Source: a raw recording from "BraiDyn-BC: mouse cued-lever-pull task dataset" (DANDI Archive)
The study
A shared collection of wide-field calcium recordings of mouse dorsal cortex. Mice learned over 15 sessions to pull a lever after a tone for water; they were also imaged at rest and, after training, under anaesthesia with sensory stimuli. The collection asks how cortex-wide activity relates to movement and learning.

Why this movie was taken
It is one of many sensory-stimulation recordings, not chosen for what it shows. Head-fixed, anaesthetised female VGluT1-Cre::Ai162 mouse VG1-GC#127, 217 days old; GCaMP6s in excitatory neurons, imaged through intact skull (population activity, not single cells). Olfactory bulbs at top, visual cortex at bottom, left hemisphere on left; the picture may be rotated or mirrored. Left panel: blue-excited fluorescence, fixed contrast. Right panel: blue minus violet dF/F, brighter = more active, against each pixel's 25th percentile in the clip, -2.9% (black) to +27.2% (white); some blood-flow signal may remain on vessels. Stimuli: right whisker pad 3.8-4.8 and 31.8-32.8 s; flashing light to left eye 13.1-14.1 and 41.9-42.9 s; white noise 22.6-23.6 and 51.2-52.2 s. 199 frames, 0-59.4 s, about 0.3 s apart, each averaging 9 raw frames, so faster changes are blurred. Excerpt of a longer recording; no behavioural video; spatial scale not recorded.

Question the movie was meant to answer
Does cortical activity change with each stimulus, where and when, and what happens between stimuli?

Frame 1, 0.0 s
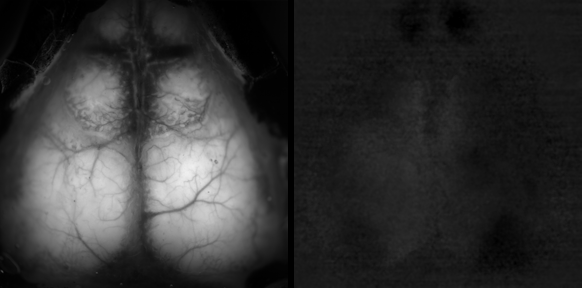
The excitatory neurons of the mouse's dorsal cortex are mostly quiet in this first frame, close to the low end of their own range for the clip. The skull-covered view takes in both hemispheres, from the olfactory bulbs through frontal and motor areas and somatosensory cortex to visual cortex, with the midline sinus and branching surface vessels dark because blood absorbs light. Firing lets calcium into VGluT1 neurons, GCaMP6s binds it and brightens, and each patch sums thousands of cell bodies and processes; the sensor decays slowly, so brief firing outlasts itself in the signal.

Whisker, light and sound signals normally reach separate cortical areas through the thalamus, the first two mainly crossing sides. The stimuli therefore test whether left barrel cortex, right visual cortex and the auditory cortex at the lateral edges respond under anaesthesia, which in other recordings often also brings spontaneous slow waves.

No stimulus has yet come. The dF/F map is nearly uniform and near baseline, with slightly higher activity beside the midline and in left parietal cortex, and lower signal in the olfactory bulbs and right posterior cortex. This is probably a lull between spontaneous events, though one frame cannot show that, and residual blood-volume differences could contribute to the faint contrast.

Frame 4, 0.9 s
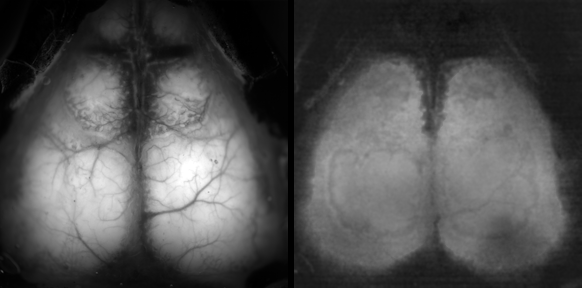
The excitatory neurons of both hemispheres have become active together, almost 3 s before the first stimulus, so this is spontaneous activity, probably the up phase of a slow wave as seen in other anaesthetised cortex. It bears out the earlier guess of a lull between events. Within 0.9 s the dF/F climbs from near baseline to roughly 12-15% in medial frontal, somatosensory and parietal cortex, but only to about 6-10% in posterior cortex. The medial and parietal areas lead slightly at 0.3 s, and the frontal and lateral areas then catch up, but 0.3 s averaging could hide a faster travelling front.

Recurrent cortical connections, the corpus callosum and thalamic loops probably recruit the two sides nearly together; GCaMP6s's slow kinetics smooth the rise. A patch in right posterior cortex, probably visual, rises least, to about 6%, though it also started lowest; its left counterpart reaches about 9%, and both trail the rest. The olfactory bulbs barely join, and the vessels and midline sinus stay darker because blood carries no sensor and absorbs light.

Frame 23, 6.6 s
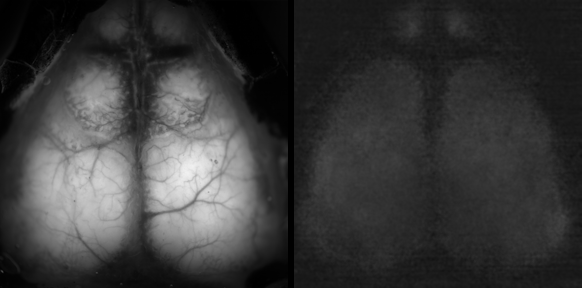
Left lateral cortex, probably barrel cortex with perhaps secondary somatosensory cortex, answers the right-whisker stimulus on the expected crossed side. It does so while the first spontaneous wave is still fading. That wave peaks at 2.1-2.4 s at about 22-25% dF/F in parietal, lateral and medial frontal cortex, and falls to about 3-8% by 3.6 s as excitatory neurons stop firing and the slow sensor trails behind.

At 4.2 s, about 0.4 s after whisker onset, left lateral activity jumps from about 6% to 9%, while the mirror area on the right holds at 6% and parietal and visual cortex are still falling. Anterolateral cortex rises too, on both sides. By 4.8 s the activity has become bilateral, but the left lateral focus stands at about 16% against 12% on the right, and the gap widens to about 5% at 5.1 s. This fits crossed thalamic input to barrel cortex that then triggers, or adds to, a wider up state through callosal and thalamic links. The local one-sided start makes a purely spontaneous wave a poorer explanation, though one trial cannot exclude it.

Activity fades from 5.4 s, the left focus still highest, and is down to about 2-4% by 6.6 s. The olfactory bulbs stay slightly raised, perhaps through separate bulb activity or residual blood-volume change.

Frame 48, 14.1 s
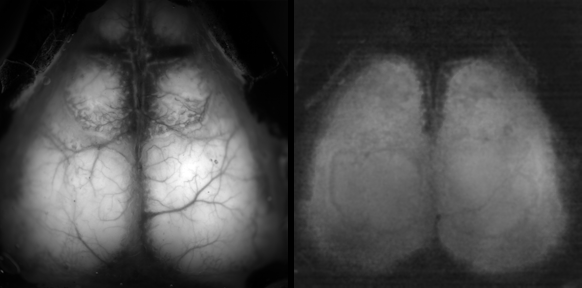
Slow waves keep sweeping the anaesthetised cortex, and one begins just as the light arrives, so this first visual trial is ambiguous. With no stimulus, posterior cortex on both sides, probably visual, reactivates at 7.2 s to about 4-5%, with thin medial strips brightening at 7.5 s; the rest keeps fading, so this is probably a local event. Cortex is nearly quiet by 9.0 s, probably a down state. At 9.9 s frontal and anterolateral cortex activate on both sides while posterior cortex stays silent; posterior cortex joins by 10.5-10.8 s, the wave peaks near 12% at 10.8-11.1 s, and by 11.7 s it is already fading, a clear front-to-back spread.

The next event starts elsewhere. At 12.9 s, about when the light comes on, a focus of roughly 5% appears in right parietal cortex, with a weaker left partner, ahead of the still-dark probable visual cortex. That timing and place favour a spontaneous start. By 14.1 s most of both hemispheres reaches about 10-13%, strongest in right lateral cortex. From 13.5 to 14.1 s right visual cortex runs 2-3% above the left, as crossed input from the left eye would predict, but right parietal and lateral cortex lean the same way, so light cannot be separated from a right-sided wave.

The olfactory bulbs fade through 9.0 s, rise slightly as the 10 s wave declines and fall again by 13.2 s, out of step with cortex.

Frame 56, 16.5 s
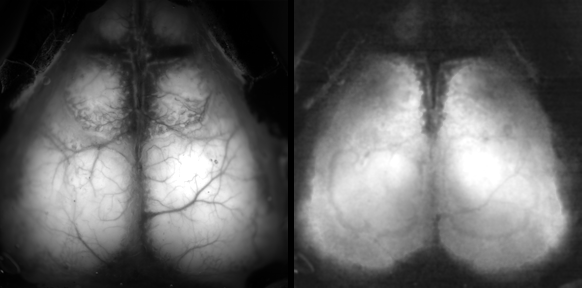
The cortex keeps building its activity for more than 2 s after the light goes off, and the strongest activity gathers in parietal cortex rather than visual cortex. Both hemispheres rise fairly evenly to 15.0 s. By 15.3 s right lateral and posterolateral cortex is ahead while medial posterior cortex lags. Between 15.6 and 16.5 s a right parietal focus climbs to the top of the display range (about 27%), with a weaker left partner.

GCaMP6s decay can prolong a signal but not make it climb this late, so neurons there are probably still firing, or have entered another up state through recurrent and callosal excitation. The focus lies near the 12.9 s start site, suggesting this region, probably medial somatosensory or posterior parietal cortex, is especially excitable. Its two-sidedness and lateness argue against a simple visual response, though light could have prolonged the wave.

Anterolateral frontal cortex stays much weaker, while the olfactory bulbs, more clearly the left, rise faintly.

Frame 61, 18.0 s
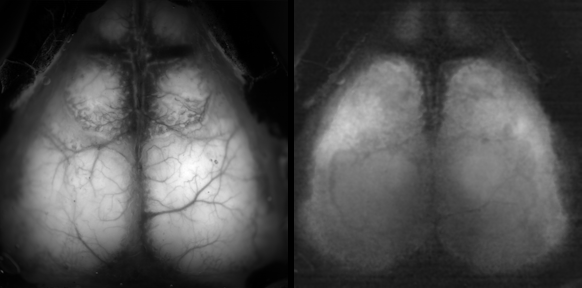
The slow wave ends in posterior cortex while it moves forward into anterolateral cortex, nearly 4 s after the light went off and with no new stimulus. The right parietal focus and its left partner peak at 16.8 s, then fall together. Medial posterior cortex is among the first areas to dim, and by 18.0 s the right focus has dropped to about 12%, less than half its peak. This near-synchronous fall over about 1 s fits excitatory neurons entering a down state, with GCaMP6s decay setting much of the visible slope.

Anterolateral cortex, about 13% at 16.5 s, brightens as the rest fades, most clearly on the left, and peaks near 20% at 17.7 s. A true rise means its neurons fired late, probably in forelimb or orofacial sensorimotor areas recruited through corticocortical connections. The right side joins slightly earlier and a little more weakly, near 18% at 17.4 s, then narrows to a small spot and a lateral strip, so the hemispheres are coupled but not identical. This back-to-front order reverses that of the 10 s wave.

The olfactory bulbs stay raised, left more than right, while most of cortex falls.

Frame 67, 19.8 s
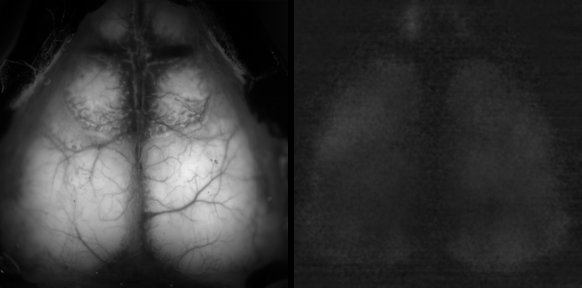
The excitatory neurons have fallen silent across nearly all of the cortex, probably a down state like that at 9.0 s. From 18.0 s the dF/F drops smoothly outside posterior cortex, losing most of its height within about 1 s and reaching about 2-4% by 19.5 s. The decay keeps the wave's final pattern: left anterolateral cortex, which fired last, stays the brightest part of cortex longest, and the right parietal focus fades in place. Such a fade without movement fits calcium clearance and GCaMP6s unbinding after firing stops, rather than continued spread.

One exception appears at the posterior edge, probably visual cortex, where activity climbs again to about 4% at 19.2-19.5 s, stronger and longer on the right, and weakens by 19.8 s. More than 5 s after the light, this is probably a local event that failed to recruit its neighbours, like the posterior one at 7.2 s, although residual blood-volume change could contribute.

The left olfactory bulb stays raised, mainly near the midline, as cortex goes silent, so its decline lags that of cortex.

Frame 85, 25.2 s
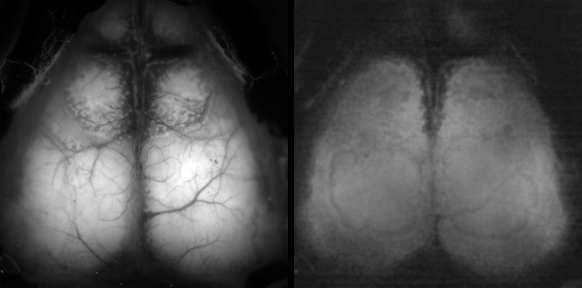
The cortex stays in a deep down state throughout the white noise, then enters another bilateral up state that begins about 0.4 s after the sound ends. Remaining activity drains away by 21.6 s. Probable visual cortex sinks furthest, to the bottom of the display range, first and more widely on the right, which fits prolonged silence, though residual blood-volume change may deepen it.

The lateral edges, where auditory cortex should lie, stay flat through the noise and at 23.7 s, so no auditory response shows, although a small one at that steep edge could be missed. Auditory cortex normally responds within tens of milliseconds, so the later wave is not a simple primary response; a delayed or sound-offset trigger remains possible, as does coincidence.

At 24.0 s a faint rise starts beside the midline, mainly in medial posterior cortex. By 24.3 s neurons along the midline, from frontal to posterior cortex, are clearly active and lateral cortex follows, while the cores of probable visual cortex lag on both sides. By 25.2 s most of cortex reaches about 8-13%, but visual cortex only 5-6%. This medial start resembles the 0.3 s wave. The left olfactory bulb has faded, and the right is raised to about 3%.

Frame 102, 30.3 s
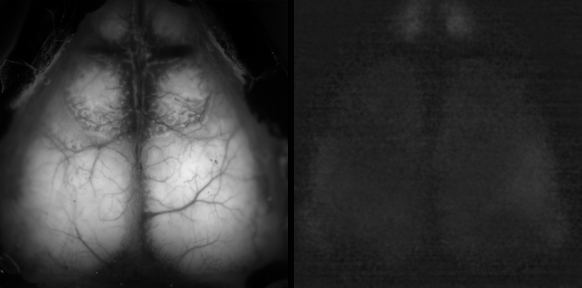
The cortex ends one up state and runs through another with no stimulus, so this second wave is spontaneous. The earlier event has mostly faded by 26.1 s, earliest in visual cortex. Posterior cortex then reactivates first: at 26.4 s visual and medial posterior areas rise on both sides, reaching about 6% at 26.7 s while frontal and lateral cortex still fall. Paired foci in medial parietal cortex join at 26.7-27.0 s, and by 27.6 s both hemispheres are active with the parietal foci brightest, near 13%.

The foci match the 12.9 s start site, but here posterior cortex leads them by about 0.3 s, so they look more like a relay that lets a local posterior event spread than its origin; callosal or shared thalamic drive probably pairs the sides. The strongest activity then shifts to lateral cortex, which peaks at about 16-18% at 28.2 s, slightly higher on the right, while parietal and medial posterior cortex already dim. Posterior activity climbs again at 29.1-29.4 s, to about 6% on the right, a local reactivation that does not spread.

Nearly all cortex is quiet by 30.3 s, a fairly clean baseline for the whisker repeat. Both olfactory bulbs rise by 27.0 s and stay raised, outlasting the cortical wave.

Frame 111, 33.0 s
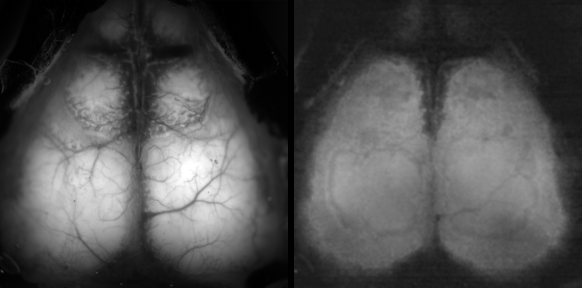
The cortex answers the second whisker stimulus with activity that leans slightly to the expected side, then grows into a bilateral up state. Excitatory neurons first fall quiet, lowest in probable visual cortex on both sides at 31.8 s, with one brief weak patch in left and then right posterior cortex at 30.9-31.2 s. By 32.1 s, about 0.3 s after onset, left lateral cortex, probably barrel cortex, is highest at about 4%, and left medial frontal cortex, perhaps whisker motor cortex, rises with it; the right side already follows about 1% behind. This fits crossed thalamic input plus fast barrel-to-motor connections, though 0.3 s averaging hides which fired first.

By 32.4 s both hemispheres are active at roughly 6-9%, with probable visual cortex lagging, and by 33.0 s most cortex reaches about 11-15%, strongest in parietal-lateral cortex on both sides. Callosal and thalamic loops probably spread the response once it starts.

The repeated onset within about 0.4 s of whisker stimulation supports an evoked up state, but the left lead is only about 1% here against about 5% at 5.1 s, so this trial is the weaker evidence and chance overlap remains possible. The olfactory bulbs fade before the cortex activates and rise slightly by 33.0 s.

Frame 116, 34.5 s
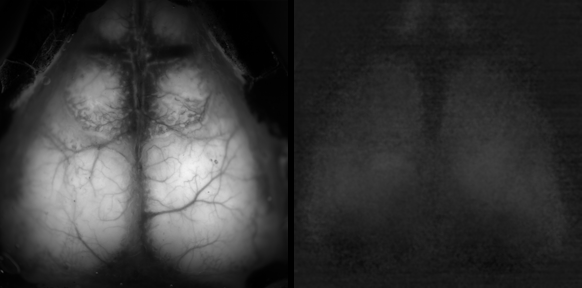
The up state that followed whisker stimulation ends quickly, and the cortex drops into a down state within about 2 s of the stimulus stopping at 32.8 s. Lateral and frontal cortex peak near 33.0 s and parietal cortex holds to 33.3 s, when medial posterior cortex is already dimming. By then the slight left lead has gone: the right parietal focus, near 15%, slightly exceeds its left partner. Whisker input may have set when and on which side the event began, while recurrent and callosal circuits shaped the rest.

From 33.6 s activity falls everywhere, fastest through 34.2 s, and is down to about 2-4% outside posterior cortex by 34.5 s. Probable visual cortex sinks lowest, to baseline, while a faint left parietal patch and a broader right lateral area linger. This back-first ending resembles those of the light-period and 27 s waves, suggesting stimulus-timed and spontaneous events share a shutdown process. The smooth fade in place mostly reflects calcium clearance and GCaMP6s decay after firing stops.

The olfactory bulbs stay faintly raised, the left slightly more, as cortex falls silent.

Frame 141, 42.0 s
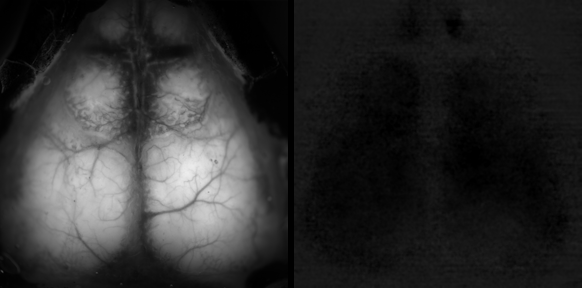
Probable visual cortex keeps activating on its own while the rest of the cortex stays silent for about 7 s, the longest gap between bilateral waves so far. Weak posterior activity at 35.1-35.4 s, mainly right, is followed by brief events on both sides at 37.2, 39.3 and 41.4 s, each rising about 3-5% from a deep trough and fading within about 1 s. They peak higher on the right and stay confined to posterior cortex. Their spacing of about 2 s suggests local up states, paired by callosal or thalamic links, that fail to recruit the silent neighbours, although residual blood-volume change could add to signals this small.

Elsewhere dF/F keeps sinking to 38.4 s and drifts slightly lower after it. That outlasts simple GCaMP6s decay, so weak residual firing is probably stopping too, perhaps under slightly deeper anaesthesia. The right parietal focus, among the most active sites in earlier waves, is now the lowest. The midline looks relatively brighter only because its sensor-poor sinus does not fall with the cortex.

At 42.0 s, just after light onset, posterior cortex shows only the fading tail of the 41.4 s event, so nothing can yet be called evoked. The quiet cortex makes this a cleaner visual trial than the first. Both olfactory bulbs fall well below baseline from 36.9 s.

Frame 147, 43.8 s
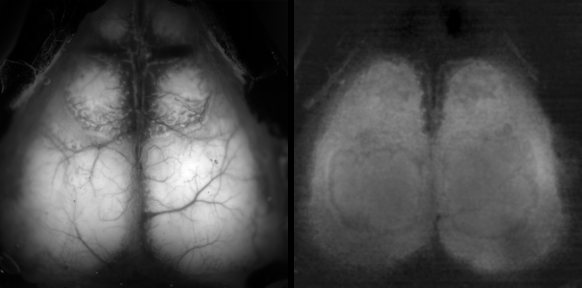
Right visual cortex gives the clearest candidate light response so far, followed by a separate wave that starts elsewhere. Just after the bilateral event of 41.4 s has faded, an elongated patch in right posterior cortex, probably primary visual cortex, rises by about 2% at 42.3 s to about 2% dF/F, holds at 42.6 s and mostly fades by 42.9 s, while the left side keeps falling, leaving it about 3% lower. This fits crossed input from the left eye through the thalamus. The local events of the preceding seconds involved both sides, which makes this one-sided, narrower patch harder to explain as another of them, although one trial cannot settle it.

At 43.2 s, just after the light ends, anterolateral and lateral cortex activate on both sides about equally, and by 43.8 s most cortex reaches roughly 8-12%. Parietal cortex, a frequent earlier start site, now lags. The wave therefore did not simply spread out from visual cortex; it was probably spontaneous, although a delayed or light-offset trigger through the thalamus is possible. The right olfactory bulb stays low.

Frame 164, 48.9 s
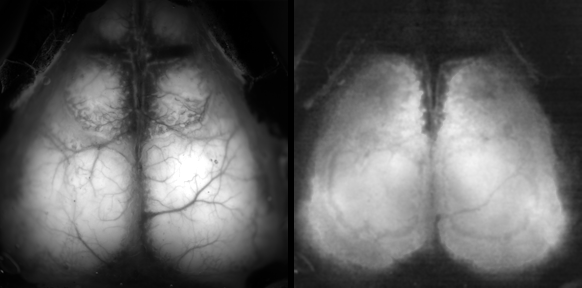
The cortex completes the wave that followed the light, then produces a stronger one with no stimulus. At 44.7 s the first wave covers both hemispheres, strongest in the lateral strips, especially on the right. It is nearly gone by 46.2 s, leaving faint right lateral and posterolateral activity, probably a down state with slow sensor decay behind it.

By 47.1 s lateral cortex leads again, more on the right, with weak frontal activity while parietal and medial posterior cortex stays quiet. Both hemispheres are active by 48.0 s. By 48.9 s paired parietal foci and medial frontal cortex reach about 20-25%, while anterolateral frontal cortex has weakened. This shift inward suggests that lateral neurons start the event and excitable parietal circuits amplify it later, as at 16.5 s. A similar lateral start without light makes a light-offset trigger for the 43.2 s wave less necessary, though not excluded.

The olfactory bulbs, still low at 47.1 s, recover toward baseline by 48.0 s.

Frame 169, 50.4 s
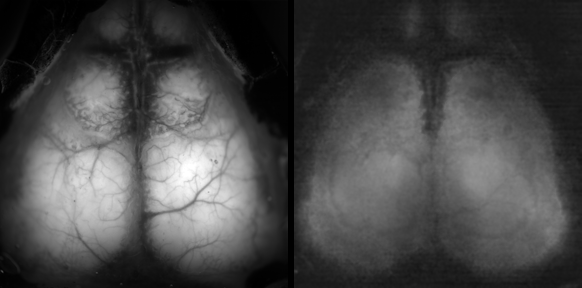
The spontaneous wave peaks and shuts down before the second white noise, with parietal neurons again its strongest participants. At 49.5 s the right parietal focus reaches the top of the display range, above its left partner, while medial posterior cortex is already dimming, most visibly on the left. Parietal activity climbing as its neighbour falls points to continued local firing, probably recurrent. The same pattern at 16.5 s followed light, so light is not needed to produce it.

From 49.8 s all regions fall together, losing about half their height or more by 50.4 s. This fits a shared entry into a down state, with slow GCaMP6s decay behind it; the parietal foci and right posterolateral edge fade in place.

The olfactory bulbs rise from 49.2 s, mainly near the midline, and stay raised as cortex falls. Similar late rises came around several earlier waves, so a loose, delayed coupling to cortex is possible, through neural feedback or residual blood-volume change.

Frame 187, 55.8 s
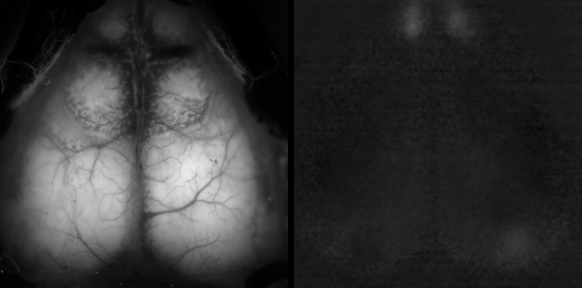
The cortex shows no distinct auditory response to the second white noise, then enters a bilateral up state within about 0.3 s of its end. While the previous wave drains during the noise, right posterior cortex, probably visual, reactivates alone to about 5% at 51.9 s, more likely another local event than a response to sound. The lateral edges show no rise. At 52.2-52.5 s the medial frontal and medial posterior strips and the paired parietal foci climb first, lateral cortex later. By 53.1 s the foci reach about 15% and medial frontal cortex about 11%, while lateral, anterolateral and visual cortex stay near 6-9%.

The wave after the first noise had a similar delay and also began along the midline, which strengthens the case for a delayed or sound-offset trigger, but spontaneous waves recur often enough, and can start medially too, to explain both.

Most areas dim from 53.4-53.7 s while the parietal foci persist longest. Posterior activity climbs again on both sides at 54.6-54.9 s, to about 4-5%, and shrinks to one right patch by 55.8 s, fitting a local reactivation that failed to spread.

The olfactory bulbs climb as cortex falls silent, to about 5% on both sides, the strongest example yet of their delayed rise. Local bulb firing or residual blood-volume change could cause it.

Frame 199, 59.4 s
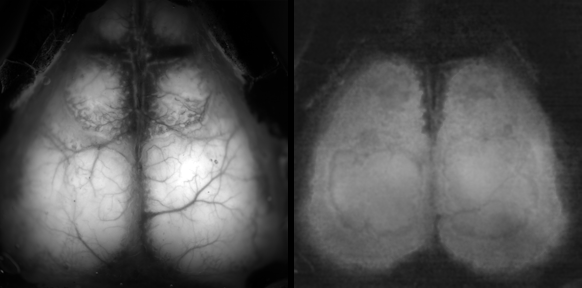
The cortex passes through one more down state, then launches a spontaneous bilateral up state about 6 s after the last stimulus. The right posterior activity is gone by 56.4 s and dF/F sinks further through 57.9 s as neurons stay silent and residual sensor signal clears. Probable visual cortex goes deepest, but still flickers: a weak left patch at 57.3 s and a fainter right one at 57.6 s, local events that do not spread.

A barely visible right parietal spot at 58.2 s may be the first sign of recovery. By 58.5 s paired parietal foci are active at about 2%, and by 58.8 s at about 7%, while probable visual cortex and anterolateral cortex lag. By 59.4 s most of the cortex is at about 10-15%, with visual cortex behind at 7-8%, lowest on the right. This suggests that excitable parietal circuits can lead a wave without sensory input, with callosal or thalamic links recruiting the rest. The lateral starts at 43.2 and 47.1 s show that they are not the only source.

The olfactory bulbs fade mostly before the cortex activates, the left more slowly, fitting their delayed, loosely coupled course.

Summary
Excitatory neurons across the anaesthetised cortex alternate between shared firing and near silence, probably up and down states of a slow wave. Recurrent, callosal and thalamic connections probably recruit both hemispheres within about 1 s. GCaMP6s reports the summed calcium, and its slow decay stretches each ending.

About eleven bilateral waves occur. Those starting near 0.3, 9.9, 26.4, 46.8 and 58.5 s begin with no stimulus on. They start in different places: medially and parietally at 0.3 s, anterolaterally at 9.9 s, in posterior cortex and then paired parietal foci at 26.4-27.0 s, laterally at 46.8 s, and in the parietal foci at 58.5 s. Parietal cortex often becomes strongest late, reaching the top of the display range at 16.5 and 49.5 s, while medial posterior cortex often dims first. Probable visual cortex also activates alone, usually on both sides, between the large waves (7.2, 19.2, 37.2, 39.3, 41.4 s). The longest gap between bilateral waves runs from about 35 to 43 s. The olfactory bulbs follow a slower, later course.

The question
The movie answers this partly. Whisker stimulation gives the best evidence: at 4.2 s, about 0.4 s after onset, left lateral cortex rises locally, and it stays up to 5% above its right counterpart, a left lead unmatched elsewhere in the clip. The repeat at 32.1 s has a similar delay but leans left by only about 1%. For light, a right posterior patch at 42.3-42.6 s, with no left partner, fits a crossed visual response; the first trial is masked by a wave already starting at 12.9 s, in which the whole right side leans higher. No distinct auditory response appears, although waves that begin along the midline start within about 0.4 s after both noises end (24.0 and 52.5 s). Between stimuli, cortex is not at rest: spontaneous waves and local posterior events alternate with silence. With two trials per stimulus and such frequent waves, chance overlap cannot be excluded. In other mice with slow waves, sensory responses also varied with the time since the last wave (PMC9722264).

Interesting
1. Parietal neurons, more on the right, keep gaining activity while neighbours fade (16.5, 49.5 s). This could mark a strongly recurrent amplifier. The pattern is fairly certain; the mechanism is a guess, and uneven expression or skull clarity could contribute to the asymmetry. Laminar recordings and local optogenetic silencing would test it.

2. Probable visual cortex often joins large waves late and sinks lowest, yet runs its own brief events, about 2 s apart at 37-41 s, that mostly do not spread; the one at 26.4 s did precede a wave. It may be loosely coupled to the rest, perhaps through its own thalamic loop, as local slow waves in sleeping mouse sensory cortex depend on the thalamic reticular nucleus (PMC6342525). The events are clear; the mechanism is a guess, and residual blood-volume change could deepen the troughs. Electrodes in visual cortex, parietal cortex and visual thalamus would test it.

3. The olfactory bulbs tend to rise about 1 s after cortex (30.3, 50.4, 55.8 s), with a moderate correlation of about 0.5, but fall far below baseline after 36.9 s. This could reflect delayed feedback, breathing-linked bulb activity or blood volume. The timing is moderately certain, the cause unknown. Cross-correlation over the full recording, with respiration, bulb electrodes and a calcium-insensitive fluorophore control, would separate these.

